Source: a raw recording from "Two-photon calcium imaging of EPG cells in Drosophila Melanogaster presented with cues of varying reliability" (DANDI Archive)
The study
The authors image EPG neurons, the head-direction (compass) cells of the Drosophila central complex, in head-fixed flies walking on an air-supported ball. They ask how cue reliability shapes the head-direction signal, and how cues are combined and learned.

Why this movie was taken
It is one of many recordings in the collection, not chosen for what it shows. Adult female fly 63 (60D05/GCaMP7f) saw a bright stripe rotating in open loop, independent of its turns; stripe speed, direction and position are not in the file. GCaMP7f brightens with calcium, a proxy for activity. The protocerebral bridge runs across the frame; each half maps the full circle of directions. Top: fluorescence. Bottom: rise above each pixel's baseline (20th percentile in this clip), where leftover brain movement also shows. Each frame averages 12 planes and 2 volumes, so depth is lost; 138 frames cover 0 to 29.88 s, about 0.22 s apart. Motion was corrected only rigidly in-plane; the picture may be rotated or mirrored; scale not recorded. The ball heading, listed to 27 s, is nearly constant until about 22 s, then changes.

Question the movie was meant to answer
Where in the bridge is EPG activity over time while the stripe rotates, and does its position or strength change, including when the fly turns?

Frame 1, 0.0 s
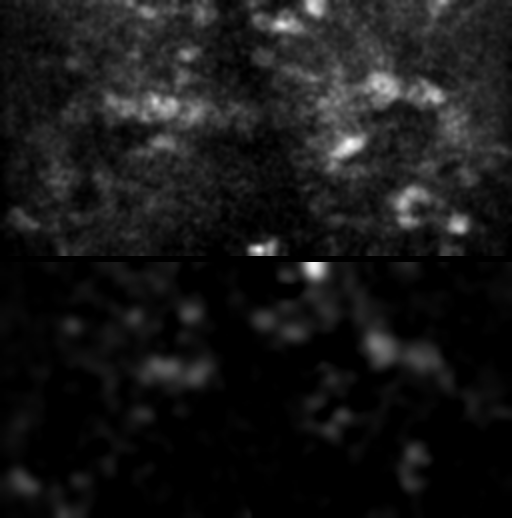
The EPG neurons form the fly's compass. From other work, each takes input in one wedge of the ellipsoid body and sends its axon to one glomerulus of the protocerebral bridge. Local excitation and broad inhibition, partly through Delta7 cells in the bridge, confine activity to one bump on the ring, which appears as a copy in each half of the bridge. PEN neurons push the bump when the fly turns, while ring neurons tie it to visual landmarks through plastic inhibitory synapses. Here the stripe rotates regardless of the fly's turns, so vision and self-motion can disagree, and the bump's movement may show which input the network follows.

At this moment EPG axons are active in both halves: neighbouring patches partway along each arm exceed their baseline, consistent with paired copies of one heading estimate. The ball heading is nearly constant now, so the fly is probably not turning much. The slanted patch nearer the midline is bright but scarcely above baseline, so its brightness need not mean raised activity. The hollow ring below one arm is probably an EPG cell body, with GCaMP7f excluded from the nucleus. The strongest rise, cut off at the tissue edge near the midline, lies off the bridge and could be a soma or brain movement. One frame cannot show whether the bump is moving.

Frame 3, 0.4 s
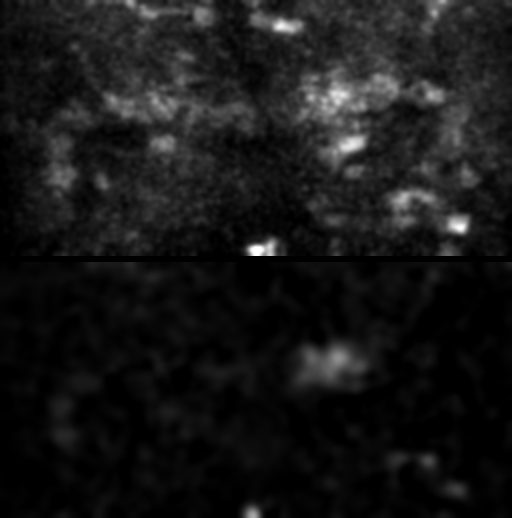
The heading bump is moving around the compass, and both copies seem to shift the same way. In one arm, EPG activity first extends toward the midline while the original patches stay active; those then fall back and the peak settles in the inner part of the arm. In the other arm, the mid-arm activity fades and a weak rise appears at the outer end. Because each half maps the full circle, a single rotating bump should move inward in one half and outward in the other, though the second copy is too faint to be sure.

The ball heading is nearly constant, so self-motion probably contributes little. Ring-neuron input from the rotating stripe may be pulling the bump, but a spontaneous drift is also possible.

The slanted patch and cell body barely shift during the later step, which argues against brain movement there. The strong edge spot vanished abruptly along with other scattered off-bridge rises, so brain movement now better explains it.

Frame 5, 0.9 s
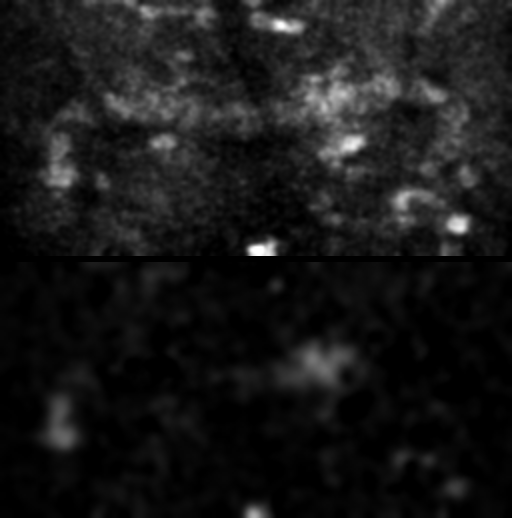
The compass bump keeps rotating, and its second copy is now clear, which supports the earlier reading that the two halves move together. In one arm, EPG axons at the outer end brighten over both steps, with the strongest rise finally at the tip. In the other arm, activity moves toward the midline as its lateral flank fades, and its peak dims by 0.9 s. One side moving outward and the other inward is what a single rotating heading estimate should produce. A faint rise in the inner part of the first arm may be that copy starting to wrap from outer to inner glomeruli, but it is close to noise.

With the ball heading nearly constant, visual ring-neuron input from the stripe remains a likely driver, though drift is not excluded. The fading flank probably combines inhibition with GCaMP7f's slow decay. The small rise at the midline edge here is a different structure, across the bridge from the one at 0.0 s; it stays steady while the bump moves, so it does not report heading.

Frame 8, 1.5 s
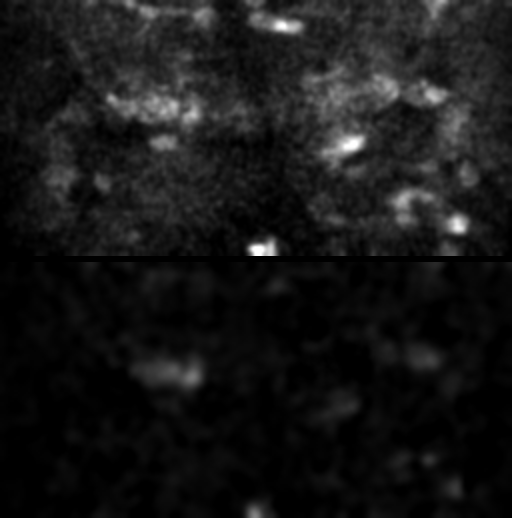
The compass has relocated its heading bump, and both copies changed together. By 1.1 s the EPG axons at the outer tip of one arm and the inner part of the other are dimming largely in place. By 1.3 s both sites have nearly gone quiet, while a new rise appears in the inner-to-middle glomeruli of the first arm and a weaker one in the outer half of the second. At 1.5 s the first-arm rise is stronger and reaches farther laterally.

These positions fit the same rotation wrapping past the ends of each half, and the faint inner rise at 0.9 s may have been its leading edge. A jump is also possible: the old bump could be suppressed by broad inhibition while visual input recruits EPG neurons elsewhere on the ring. Fading before regrowth hints at this, but sampling every 0.22 s could hide a fast sweep, and a reversal is not excluded. The ball heading remains nearly constant, so the fly's own turning is an unlikely cause.

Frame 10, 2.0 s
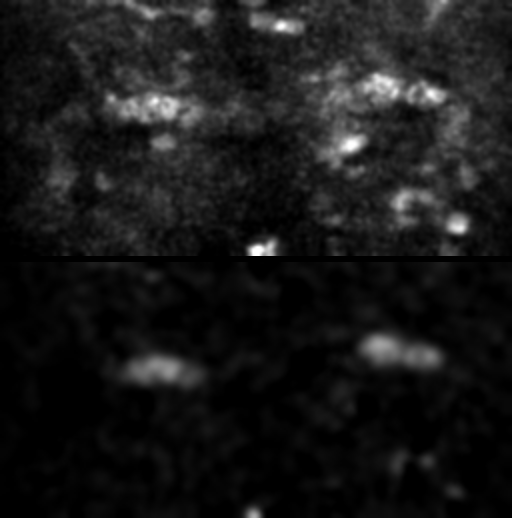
The heading bump is strengthening and still rotating in its earlier direction. In the first arm, the EPG peak shifts outward from the inner glomeruli to mid-arm by 1.7 s, and the inner end then lags as the lateral side fills in. In the second arm, the outer patch leads at 1.5 s, but its neighbour toward the midline overtakes it by 1.7 s. By 2.0 s both patches are brighter, probably adjacent glomeruli sharing one bump.

This resumed opposite motion favours wrapping over the reversal considered earlier, though a jump is still possible. The network is probably recruiting EPG neurons ahead of the bump while local excitation rebuilds it; GCaMP7f's slow decay would keep trailing glomeruli bright. If it wrapped, the bump is again mid-arm after roughly 2 s, near a full circuit. With the ball heading nearly constant, the stripe remains a candidate driver, but its unknown speed leaves that untested.

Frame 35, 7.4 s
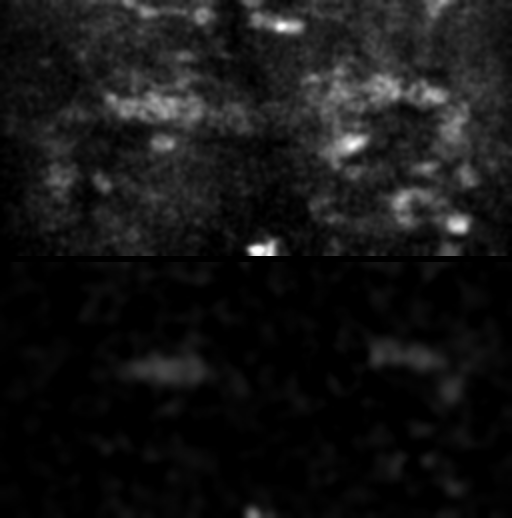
The compass is repeating the circuit seen earlier, at about the same pace. From 5.5 to 5.9 s EPG activity strengthens mid-arm on both sides. The second-arm copy then moves into the inner glomeruli by 6.5 s, while the first-arm copy leaves mid-arm and appears at the outer tip. Both fade largely in place, are almost gone at 7.0 s, and return weakly by 7.4 s in nearly the 5.5 s pattern.

This recurrence after about 1.9 s, in the same direction and with the ball heading nearly constant, makes the rotating stripe a better explanation than drift or reversal. The weaker bump at 7.4 s than at 2.0 s is not lasting decline, since the bump was strong again at 5.9 s; strength seems to depend on heading. Ring-neuron drive may be weak over part of the circle, perhaps when the stripe is poorly seen, letting inhibition quiet the bump, though uneven labelling or depth could contribute. The gap still leaves wrapping and jumping unresolved.

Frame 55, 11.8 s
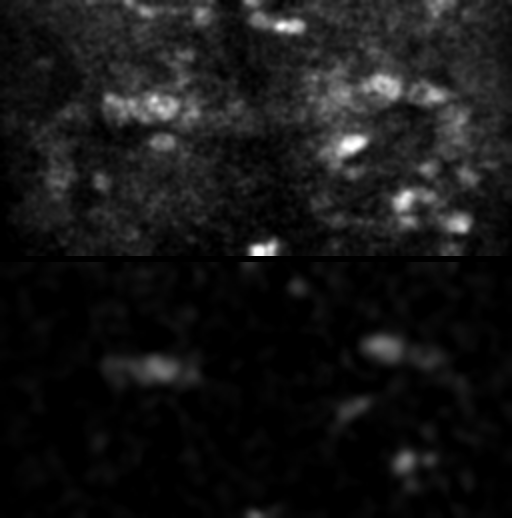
The compass is still circulating its heading bump in the same direction at the same pace. Both copies are mid-arm at 9.8 s and again at about 11.6-11.8 s, so a circuit still takes close to 1.9 s. With the ball heading nearly constant, such regularity keeps stripe-driven ring-neuron input the best explanation.

At 10.0 s the first arm is almost silent while the second shows activity passing from mid-arm to inner glomeruli. That gap is therefore probably local, from sparse labelling or depth. By 10.9 s both arms are nearly quiet, so that dip looks network-wide, and the weak bump at 7.4 s resembles the recovery from it. In the second arm, activity returns in outer glomeruli at 11.1 s and then shifts inward, favouring wrapping.

The slanted patch now stays raised throughout the cycle, so slow brain movement is likelier than heading activity. The cell body brightens with the mid-arm bump and may be an active EPG soma, but movement could contribute.

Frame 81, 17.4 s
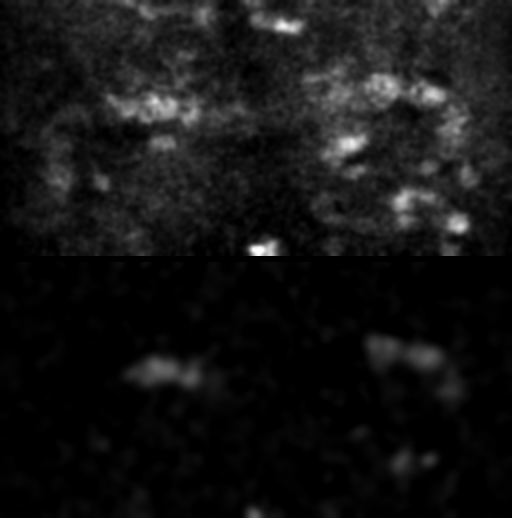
The compass keeps following the same rotating input, in the same direction at about 1.95 s per circuit, with no clear lasting loss of bump strength. The 17.4 s pattern is slightly earlier in the circuit than at 11.8 s: the second-arm bump still includes more lateral glomeruli. With the ball heading nearly constant, this steadiness keeps stripe-driven ring-neuron input the best explanation. The bump's average timing does not drift against a fixed clock, so if the stripe turns at constant speed its offset to the compass is stable, although the stripe's actual position is unknown.

The dip recurs at the same phase and is deepest at 12.9 s, when both arms fall almost to baseline. Again, after EPG activity reaches the first arm's outer tip and the second arm's inner glomeruli at 16.1 s, both are almost quiet by 16.6 s. Activity then returns in outer second-arm glomeruli and shifts inward by 17.4 s, favouring wrapping. Weak visual drive there, letting inhibition dominate, remains a guess.

The slanted patch has lost its rise, supporting slow brain movement. The cell body stayed dim during the strong mid-arm bump at 15.5 s, weakening my earlier active-soma reading.

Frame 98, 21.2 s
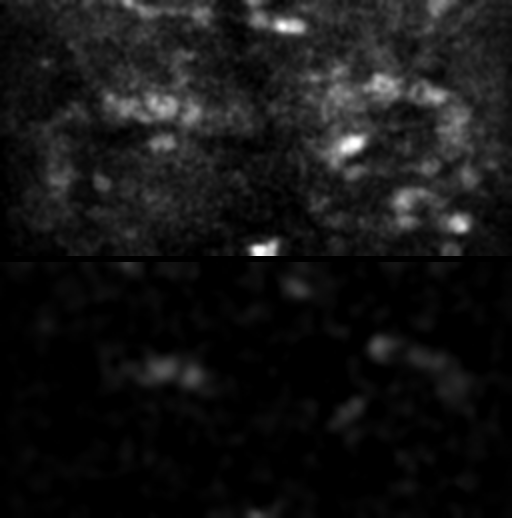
The compass is still circulating its bump in the same direction at about 1.9 s per circuit, but EPG neurons are re-forming it less strongly in this latest cycle. Two circuits after 17.4 s, both copies are back mid-arm at 21.2 s, visibly dimmer than at 17.4 or 19.2-19.4 s. In the second arm, activity spans mid-arm and inner glomeruli at 19.6 s, then settles inward. The first arm fades mid-arm and brightens weakly at its outer tip. Both nearly go quiet at 20.5 s before recovering, so the usual dip recurs.

The second arm's return, lateral at 20.9 s and reaching inward by 21.2 s, again fits wrapping. Weaker visual drive or stronger inhibition could explain the slow rebuilding, but one cycle does not show lasting decline. It precedes the listed heading change near 22 s, so a link to turning is only a guess. The slanted patch and an off-bridge spot are raised again, so a small focus shift could contribute, although they were also raised during the strong bump at 19.4 s.

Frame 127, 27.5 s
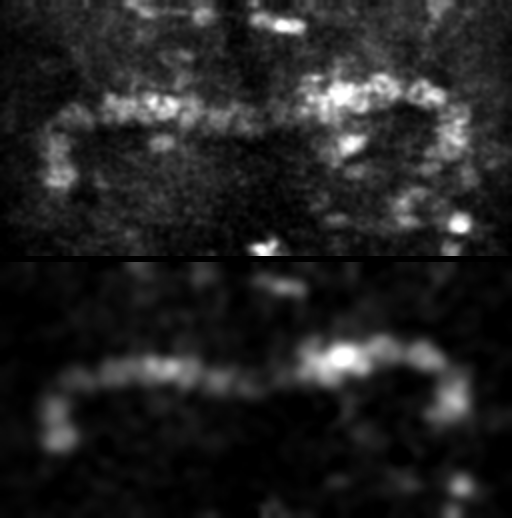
The compass has entered a much more active state while still following its rotating input. After a last near-silent moment at 21.6 s, EPG axons brighten in both halves from about 22.2 s and approach full strength by 23.3 s. The bump first lingers at the first arm's outer tip and the second arm's inner glomeruli until 22.9 s, later than in earlier circuits, then is back in step by 23.3 s. The slanted patch and ringed cell body do not rise, which argues against general brightening, though other off-bridge spots do.

The listed heading swings 51° between 22 and 23 s and keeps changing, so walking or arousal probably raised EPG gain; in other walking flies, bump amplitude varies with turning speed (PMC5440168). Here the link is only correlative. Heading then reaches about -100°, yet the bump keeps its average place in the roughly 2 s circuit to within about 30°, so turning has not visibly overridden the stripe.

The gain is uneven. The first arm's inner end and the second arm's outer glomeruli, almost silent before, rise about six- to eightfold, against roughly two- to fivefold elsewhere. They light up at 26.4-26.8 s ahead of mid-arm, filling the old dip and favouring wrapping. As before, the bump dwells at sites and relocates quickly; at 26.6 and 27.5 s old and new sites overlap, from brief competition or from fast movement blurred by averaging and GCaMP7f decay.

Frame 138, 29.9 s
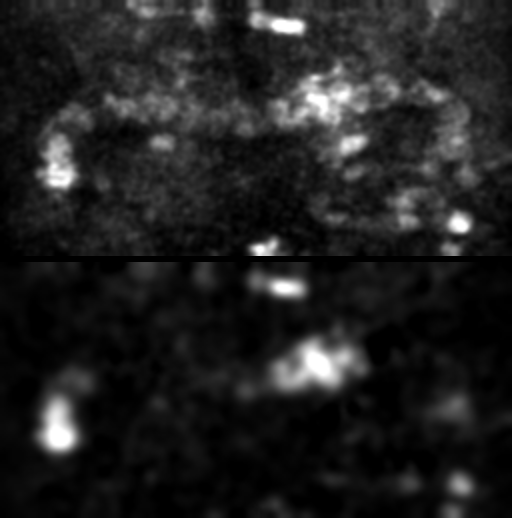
The compass remains in its active state and completes another circuit in the same direction. The mixed pattern of 27.5 s recurs at 29.4 s, and the first arm's outer tip plus the second arm's inner glomeruli are active at 27.9 s and again at 29.9 s. The roughly 2 s period is therefore unchanged, still consistent with stripe-driven ring-neuron input. The listed ball heading ends at 27 s, so turning cannot be compared here.

The formerly quiet phase stays filled. At 28.4 s, EPG activity persists at these sites while the first arm's inner end and the second arm's outer glomeruli begin to rise. Each half's two ends represent neighbouring headings, so this overlap favours wrapping; by 29.0 s the first-arm copy has moved outward and the second-arm copy inward.

The broad band at 29.4 s spans far more glomeruli and is dimmer. Its recurrence at the same phase suggests a fast transition, with GCaMP7f decay leaving the old site visible, although brief competition remains possible.

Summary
EPG neurons represent heading as one bump on the ellipsoid-body ring, copied into both halves of the bridge. From other work, local excitation and broad inhibition shape it, ring neurons tie it to visual cues, and PEN neurons move it during turns. Here both copies circulated in a consistent direction, one outward and the other inward along their arms, at about 1.95 s per circuit, while ball heading was nearly constant until about 22 s. The rotating stripe is the likeliest driver: four other open-loop recordings, from this fly and two others, share this period or about twice it, as an external clock would predict. Until then the bump nearly vanished at a repeated phase, after reaching the first arm's outer tip and the second arm's inner glomeruli (7.0, 12.9, 16.6 and 20.5 s). From about 22 s, when ball heading began changing, EPG activity rose severalfold and the dip filled in. The circuit kept its period and average timing to the end, with longer dwells at the same sites. Probably walking or arousal raised EPG gain, but this is one correlated transition.

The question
Partly answered. Activity visits paired sites: mid-arm in both halves (2.0, 5.9, 11.8, 19.4 s), then the first arm's outer tip with the second arm's inner glomeruli (clearest at 29.9 s). The first arm's inner end and the second arm's outer glomeruli complete the circle, clearest at 26.8 and 28.4 s, so wrapping is favoured over jumping, but not proven. Strength clearly changes: whole-bridge activity above baseline averages more than five times higher after 23 s. Position hardly responds to turning: the bump lingered briefly near 22.5-22.9 s, then regained its timing to within about 30° of the earlier circuit, although heading had reached about -100° by 27 s. This assumes constant stripe speed; actual stripe position is unknown, and heading ends at 27 s.

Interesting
1. The compass sector almost silent in the quiet fly, the two ends of the arms that close the circle, gained most in the active state, about six- to eightfold against two- to fivefold elsewhere. Another recording from this fly shows the same pattern. Recurrent drive may carry the bump where vision is weak: some fly arenas leave a gap behind the fly where a bar is invisible (90° in PMC10881393), but this one's layout is not given. Confidence is moderate, given uneven depth sampling. Test: align EPG and ring-neuron activity to stripe position during rest and walking.

2. As the fly began turning, the bump overstayed at one site by roughly half a second, then caught up. Self-motion could briefly compete with vision, or a stronger bump could resist displacement. Dwelling and quick relocation occur in both states, so uneven learned ring-neuron synapses or uneven labelling may also contribute. Confidence is moderate for the delay, low for the cause. Test: repeat over many walking onsets, silencing PEN neurons.

3. EPG gain may not follow movement alone. Three of four other recordings show a stronger bridge signal during turning, but one shows no difference. Here, a compact off-bridge structure near the midline also brightens late and pulses with the circuit, suggesting an active labelled cell or neurite, whereas the spot beside the ringed cell body only rises steadily and could reflect focus. Confidence is low. Test: examine single planes with an activity-independent red marker and track forward walking as well as turning.

